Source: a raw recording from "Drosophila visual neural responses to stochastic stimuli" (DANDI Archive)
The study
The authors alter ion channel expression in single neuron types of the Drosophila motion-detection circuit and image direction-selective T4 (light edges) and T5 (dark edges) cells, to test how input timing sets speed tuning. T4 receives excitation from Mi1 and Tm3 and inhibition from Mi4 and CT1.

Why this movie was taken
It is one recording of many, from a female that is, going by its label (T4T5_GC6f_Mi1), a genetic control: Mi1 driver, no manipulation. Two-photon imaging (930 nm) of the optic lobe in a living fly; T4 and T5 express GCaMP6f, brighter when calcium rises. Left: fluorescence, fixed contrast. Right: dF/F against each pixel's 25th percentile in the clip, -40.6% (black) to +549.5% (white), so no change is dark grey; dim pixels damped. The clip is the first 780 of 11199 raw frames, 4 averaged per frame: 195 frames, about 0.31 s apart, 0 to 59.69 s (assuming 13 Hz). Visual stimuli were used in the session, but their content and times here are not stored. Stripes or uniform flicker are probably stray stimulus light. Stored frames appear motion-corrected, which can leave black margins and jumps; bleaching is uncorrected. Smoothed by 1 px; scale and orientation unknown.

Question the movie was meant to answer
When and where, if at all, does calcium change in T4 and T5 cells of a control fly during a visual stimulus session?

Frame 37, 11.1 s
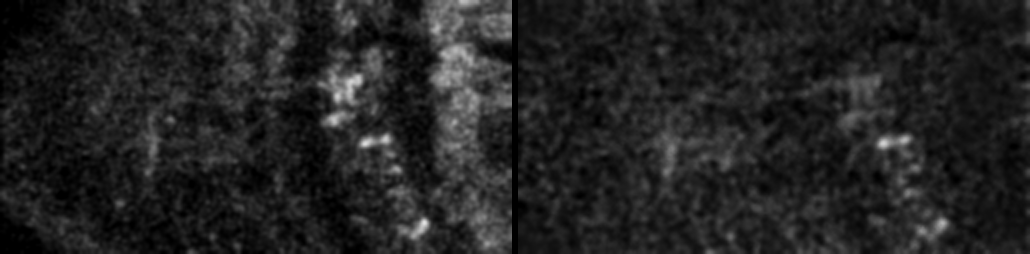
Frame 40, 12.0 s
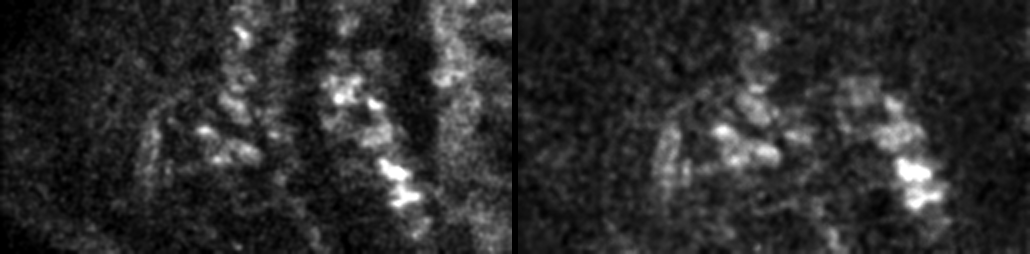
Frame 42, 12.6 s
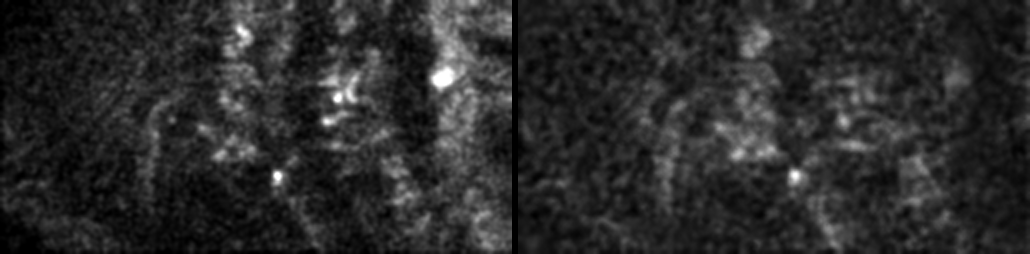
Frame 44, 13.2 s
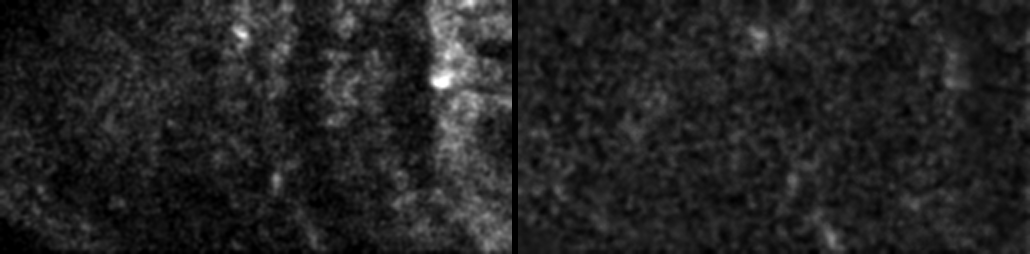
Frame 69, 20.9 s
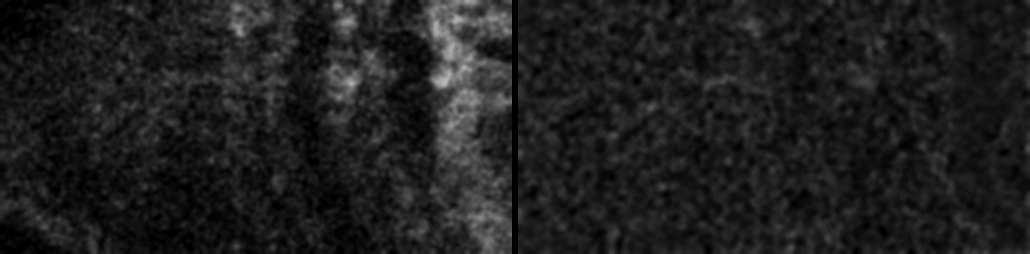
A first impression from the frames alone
The first and third large responses look like the same sequence replayed 156 frames (48.0 s) apart, to about one frame. Seen: the low far-strip spot peaks at 9.5 s and again at 57.5 s. A row of boutons, including what looks like the same bouton pair, is active at 11.1 and 59.1 s. The lower inner-band clumps match at 11.7 and 59.7 s. All three landmarks are 156 frames apart. The 34 s response starts at similar places, but its upper cluster and lower end run about 23.4 s after the first response, so it is not simply the midpoint. The notes report a loose recurrence of about 23 s; this match is tighter. Inference: one stimulus presented twice, driving the same T4/T5 terminals with little trial-to-trial jitter, and a related but different stimulus at 34 s. The 0.31 s sampling and only two matching episodes limit confidence.

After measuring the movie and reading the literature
A fly's motion cells repeat a response sequence
In one fly's motion-detecting cells, much the same nerve endings light up in a similar order twice, about 48 seconds apart, and five other flies respond at nearly the same times, which suggests a repeating visual stimulus, although no stimulus record was available to prove it.

The decisive tests, alignment with stimulus records and a third pass in the full recording, could not be run. What follows about cause is inference.

T4 and T5 cells each watch a small patch of the fly's view and answer to motion in one direction (established knowledge), so an edge sweeping across the eye should light their processes one after another. The first reader noticed that the response at 10-12 s seemed to recur at 58-60 s. Seen: the low spot, upper cluster, bouton pair and lower clumps come up in similar order. Frames 31-39 match best 156 frames later, rank 1 of 145 lags in both the dF/F panel and the raw fluorescence panel; reversing or shifting frame order weakens the match. Stored frames are not duplicated and hardly move.

Two measurements narrow the claim. Of 33 regions chosen from the first pass alone, 26 follow the pattern at about 156 frames, but 22 also follow it at about 76, the 34 s event. And their lag varies by 2.47 frames; the 1.16 found earlier came from regions chosen as active both times. So the recurrence is real and ordered, but 'to about one frame' holds for the picture as a whole (8 of 9 frames at 156.0-157.6), not for every terminal.

Other flies point to the cause. Main's burst times are shared by all five others, uniquely so in four; 3115 ties with a false alignment. The 156-frame sequence is clear in 2 of 5, weak in 1, and unspecific or absent in 2, where movement is a problem. Extra bursts occur in three flies. A shared stimulus programme explains this better than anything inside the fly.

The 34 s response may be motion the other way. Bursts 1 and 3 run in clearly opposite order in 2 of 6 flies, weakly in 1, not in 2, and slightly the same way in 1; bursts 2 and 4 are opposite in 4 of 5. The main fly shows neither, so there the reading is untested. Edge polarity is a guess.

The nearest paper opened, PMC13211874, begins T4/T5 recordings with repeated light and dark edges in four directions to select terminals. Nothing biological remains new; what is left is a recovered 48 s loop for these files. The source paper could not be opened. I put one repeated stimulus epoch at 93%, and call the finding ordinary.

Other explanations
1. Spontaneous sequence: shared burst times in six different flies make it very unlikely (0.01).
2. Duplicated or spliced frames: 0 duplicates; amplitudes and some structures differ. Excluded for stored frames.
3. Registration or movement: shifts at most 0.1 px in main's matched windows. Excluded in main; not in 2976 and 2422, whose maps stripe frame by frame.
4. dF/F display, baseline or 4-frame averaging: the raw fluorescence panel gives the same result in main. A per-pixel baseline fixed for the clip cannot create a time order; averaging blurs times within 0.31 s but cannot make a 48 s recurrence. Taking only the first 780 frames cannot create it either, but truncates the second pass and allows no third.
5. Same terminals lit without order: reversed pairing and cyclic shifts fit worse in main.
6. Two different stimuli sharing a place, as the 34 s event partly does: this is the serious rival in main, where 22 of 33 first-pass regions also match near lag 76. The 3027 and 3115 results favour a repeat. About 0.05.

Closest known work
Nearest, PMC13211874 (opened in passages): T4/T5 recordings always began with ON and OFF edges moving in four directions, each direction shown at least twice, averaged across repetitions to select terminals, then clustered by location and response timing. Same: a repeated edge stimulus at recording start and place-specific timing. Differs: another laboratory, 20 deg/s, pseudorandom order; no single-trial timing comparison in the passages read. What is left as new here: only the recovered 156-frame loop for these archive files, not a biological finding.
PMC5047565 (opened in passages): lobula plate regions respond by direction as a topographic map. Differs: gratings; no repeat-to-repeat timing in the passages read.
PMC10673857 (opened in passages): T4/T5 imaging with expanding discs shown repeatedly to centre the field; not this sequence.
PMC5582866 (abstract only): four T4/T5 subtypes, each tuned to a cardinal direction.

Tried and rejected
Half-rise lags per region gave a median of 154.9, biased by the truncated second pass. A running-median baseline gave NaN at lag 156 and was replaced. Whole-clip lag curves are dominated by baseline drift. Peak frames in preset windows (40, 81, 112, 152, 195 in main) were first used to show shared timing, but any window returns a peak, so they were replaced by unwindowed circular-shift tests. Lag SDs from regions active in both passes were inflated in precision; first-pass selection gives larger values in main and 3027. Reversal between bursts 1 and 3, and 2 and 4, was sought in main and not found. Not run: frame correlation over all 11199 frames, raw 13 Hz jitter, alignment to stimulus records; none of these data were available.

